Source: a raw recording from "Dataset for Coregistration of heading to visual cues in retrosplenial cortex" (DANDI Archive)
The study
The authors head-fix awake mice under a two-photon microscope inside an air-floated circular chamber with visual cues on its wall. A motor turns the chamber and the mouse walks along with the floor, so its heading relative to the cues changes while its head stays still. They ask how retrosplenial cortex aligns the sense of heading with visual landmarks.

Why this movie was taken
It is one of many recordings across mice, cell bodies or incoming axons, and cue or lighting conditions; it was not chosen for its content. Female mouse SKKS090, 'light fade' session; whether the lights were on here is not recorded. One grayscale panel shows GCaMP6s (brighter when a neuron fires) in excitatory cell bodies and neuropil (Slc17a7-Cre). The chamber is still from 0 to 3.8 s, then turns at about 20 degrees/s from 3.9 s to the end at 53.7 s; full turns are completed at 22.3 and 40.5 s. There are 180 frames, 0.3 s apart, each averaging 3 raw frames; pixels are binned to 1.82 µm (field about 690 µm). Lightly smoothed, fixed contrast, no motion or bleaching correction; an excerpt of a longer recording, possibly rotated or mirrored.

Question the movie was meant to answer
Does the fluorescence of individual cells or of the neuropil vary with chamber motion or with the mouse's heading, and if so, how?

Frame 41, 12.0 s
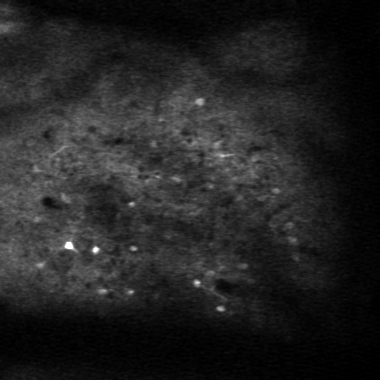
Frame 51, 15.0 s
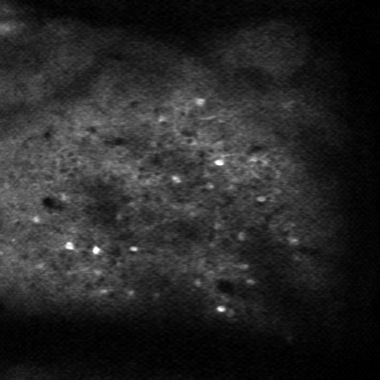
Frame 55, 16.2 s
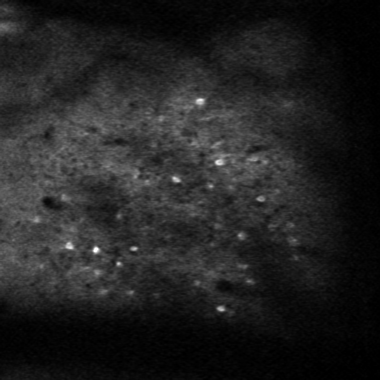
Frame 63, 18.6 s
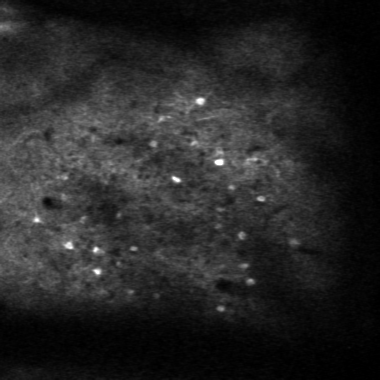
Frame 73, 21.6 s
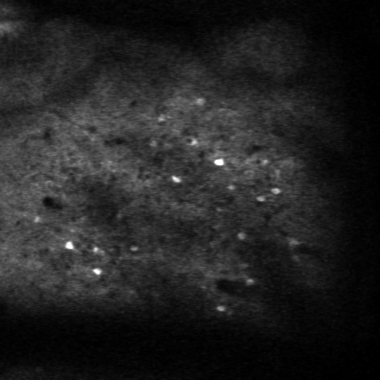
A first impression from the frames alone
Tissue-wide pulses about once per quarter turn, with fine structure changing as well. Seen: neuropil and many somata brighten together near 9, 15, 19, 23.5, 28, 33, 36, 40, 46 and 50 s, and different thin processes appear or vanish around each pulse. A pulse near 105 degrees occurs on all three turns (about 9.0, 27.9 and 45.9 s), and one near 220 degrees on all three, though the third starts nearer 195. The background does not predict a four-per-turn rhythm. It could be a fourfold cue or stepping pattern, a 4 to 5 s arousal rhythm that matches this speed by chance, or the chamber loading the head mount so the brain moves axially. The structural change favours movement for at least part of it (inference). If mechanical, it would create false angular tuning in every cell of the session.

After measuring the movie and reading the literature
Tissue-wide brightening pulses show no detected chamber-angle lock
Every few seconds the imaged patch of this mouse's brain brightens together by about a tenth, but in two and a half turns the pulses did not return reliably at the same chamber angle, and they are probably ordinary shared brain activity, though small movements accompany them and a contribution from movement cannot be ruled out.

What cannot be settled comes first: there is no calcium-independent channel, z-stack or behavioural record, so the cause of these pulses is untested. The matched movement-balance test also came out against my earlier argument.

What is seen is that neuropil in this awake mouse's retrosplenial cortex brightens across the field in 13 irregular pulses, by up to about 11%. Many cells join: in 12 of 13 pulses more of 43 variable blobs rise than fall by over 30%. Their branches and cell bodies differ from pulse to pulse.

Angle locking was not detected. Turn profiles correlate at 0.11, -0.30 and 0.08 (p = 0.58). The rhythm of 4.3 cycles per turn is no sharper than noise (p = 0.49). The near-coincidence at 106-113 degrees is borderline, 7-9% by chance, and was noticed before it was tested. Locking weaker than about 3% would be missed. None of five other movies repeats by angle, although one had too little sensitivity to count.

Movement is harder to dismiss than I first reported. Image motion correlates with neuropil in this movie (r = 0.33) and in five of six overall, p < 0.001. After brightness is equalised, 16.5% of pixels rise and 17.1% fall, above trough-to-trough change (11.6/12.0%) and similar to a 1.5-pixel test shift (13.7/13.5%). In rec_16005564 pulse size follows displacement (r = 0.59). Against movement as the main cause here, pulse size barely follows displacement (r = 0.14), three of 13 pulses occur with under a quarter pixel of it, and residual maps do not repeat between pulses (-0.03) as one stereotyped displacement would. In rec_16005529 pulses occur without motion correlation.

A uniform laser or blood-related gain fits the field-wide brightness and the scaling dark gaps, but not cell rises above 30%. An additive light leak is excluded by the dark border. I therefore favour shared calcium activity, about 68%, with some movement contribution about even odds. Walking or arousal as the driver is inference. The absence of fast-rise, slow-decay shape counts against it, though 0.3 s averaging blurs this.

Processing is unlikely to create the pulses: there are no repeated frames and one fixed contrast. Averaging three frames can hide fast jitter, missing motion correction can alter fine structure, and this short excerpt, with one speed and 3.9 s of stillness, can make irregular pulses look periodic.

Coherent neuropil fluctuation is known in V1 (PMC5519560), and run-speed modulation in this area. Only the setting is new. The source paper, in passages read, subtracts neuropil and does not discuss pulses. The finding is ordinary.

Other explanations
1. Movement, axial or lateral, as the main source: about 14%; as some contribution, about 50%. For: motion-neuropil r = 0.33 here and p < 0.001 in 5 of 6 movies; balanced residual; in rec_16005564 amplitude follows displacement (r = 0.59) and largest step (0.68), and largest step also in rec_16005536 (0.53) and rec_16005549 (0.44). Against: residual maps differ between pulses; amplitude-displacement r only 0.14 in main; registered shift SD 0.27/0.20 px and signed shift uncorrelated with neuropil (0.06/-0.07); pulses in rec_16005529 show no motion correlation (r = -0.04, p = 0.90). Axial movement itself is untested. Chamber-angle loading specifically: about 4%, no angular repeat detected.
2. Fourfold cue or angle-locked stepping: about 6%. For: tight triplet (7-9% by chance), power at 4.0 is 0.68 of the maximum. Against: turn correlation -0.04; not detected in 5 of 5.
3. Laser, light leak or blood-related gain: about 8% as main. For: nearly uniform field gain and scaling dark gaps. Against: cell rises over 30% cannot follow a 10% gain; an additive leak would raise the dark border equally, but its absolute slope is 0.023 of neuropil; GFP changes are about 1% at locomotion onset.
4. True 4-5 s arousal clock: about 4%; period not above noise (p = 0.49), and rec_16005551 differs.

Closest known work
Nearest: PMC5519560 (opened), V1 neuropil calcium fluctuations coherent over at least 200 um, stronger between neuropil patches than cells, dependent on brain state. Same: coherent neuropil in mouse cortex, GCaMP6s among indicators. Differs: V1, grating-trial noise correlations, no rotation. Left as new: only that such pulses occur in these six retrosplenial clips during chamber rotation, a new setting rather than a new phenomenon.
PMC7438634 (opened): 25.9% of RSC excitatory cells correlate positively with run speed in darkness. Same area and plausible driver; single cells, no pulses described in passages read.
PMC12119086 (opened): GFP changes about 1% at locomotion onset, attributed mainly to haemodynamic occlusion; notes locomotion also moves the brain. Same kind of confound, much smaller.
PMC10238096 (abstract only): arousal and movement signal in cholinergic and noradrenergic axons across dorsal cortex.
PMC7318612 (abstract only): z-motion artefacts during behaviour.
PMC10082791 (opened): source.

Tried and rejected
Quarter-turn locking by turn correlation, angle spectrum and autocorrelation: none detected. Peak triplets at four thresholds: 7-9% by chance. Clock-like period against autoregressive noise: p = 0.49. Injected-signal sensitivity: about 3%. Single-soma tuning as positive control: failed. Up/down balance as evidence against movement: WITHDRAWN, because thresholds differed; matched test does not separate pulses from movement. One-sidedness of raw pixels: does not separate calcium from global gain. Texture similarity: inconclusive without an axial control. Checks failed and were rerun as a check.

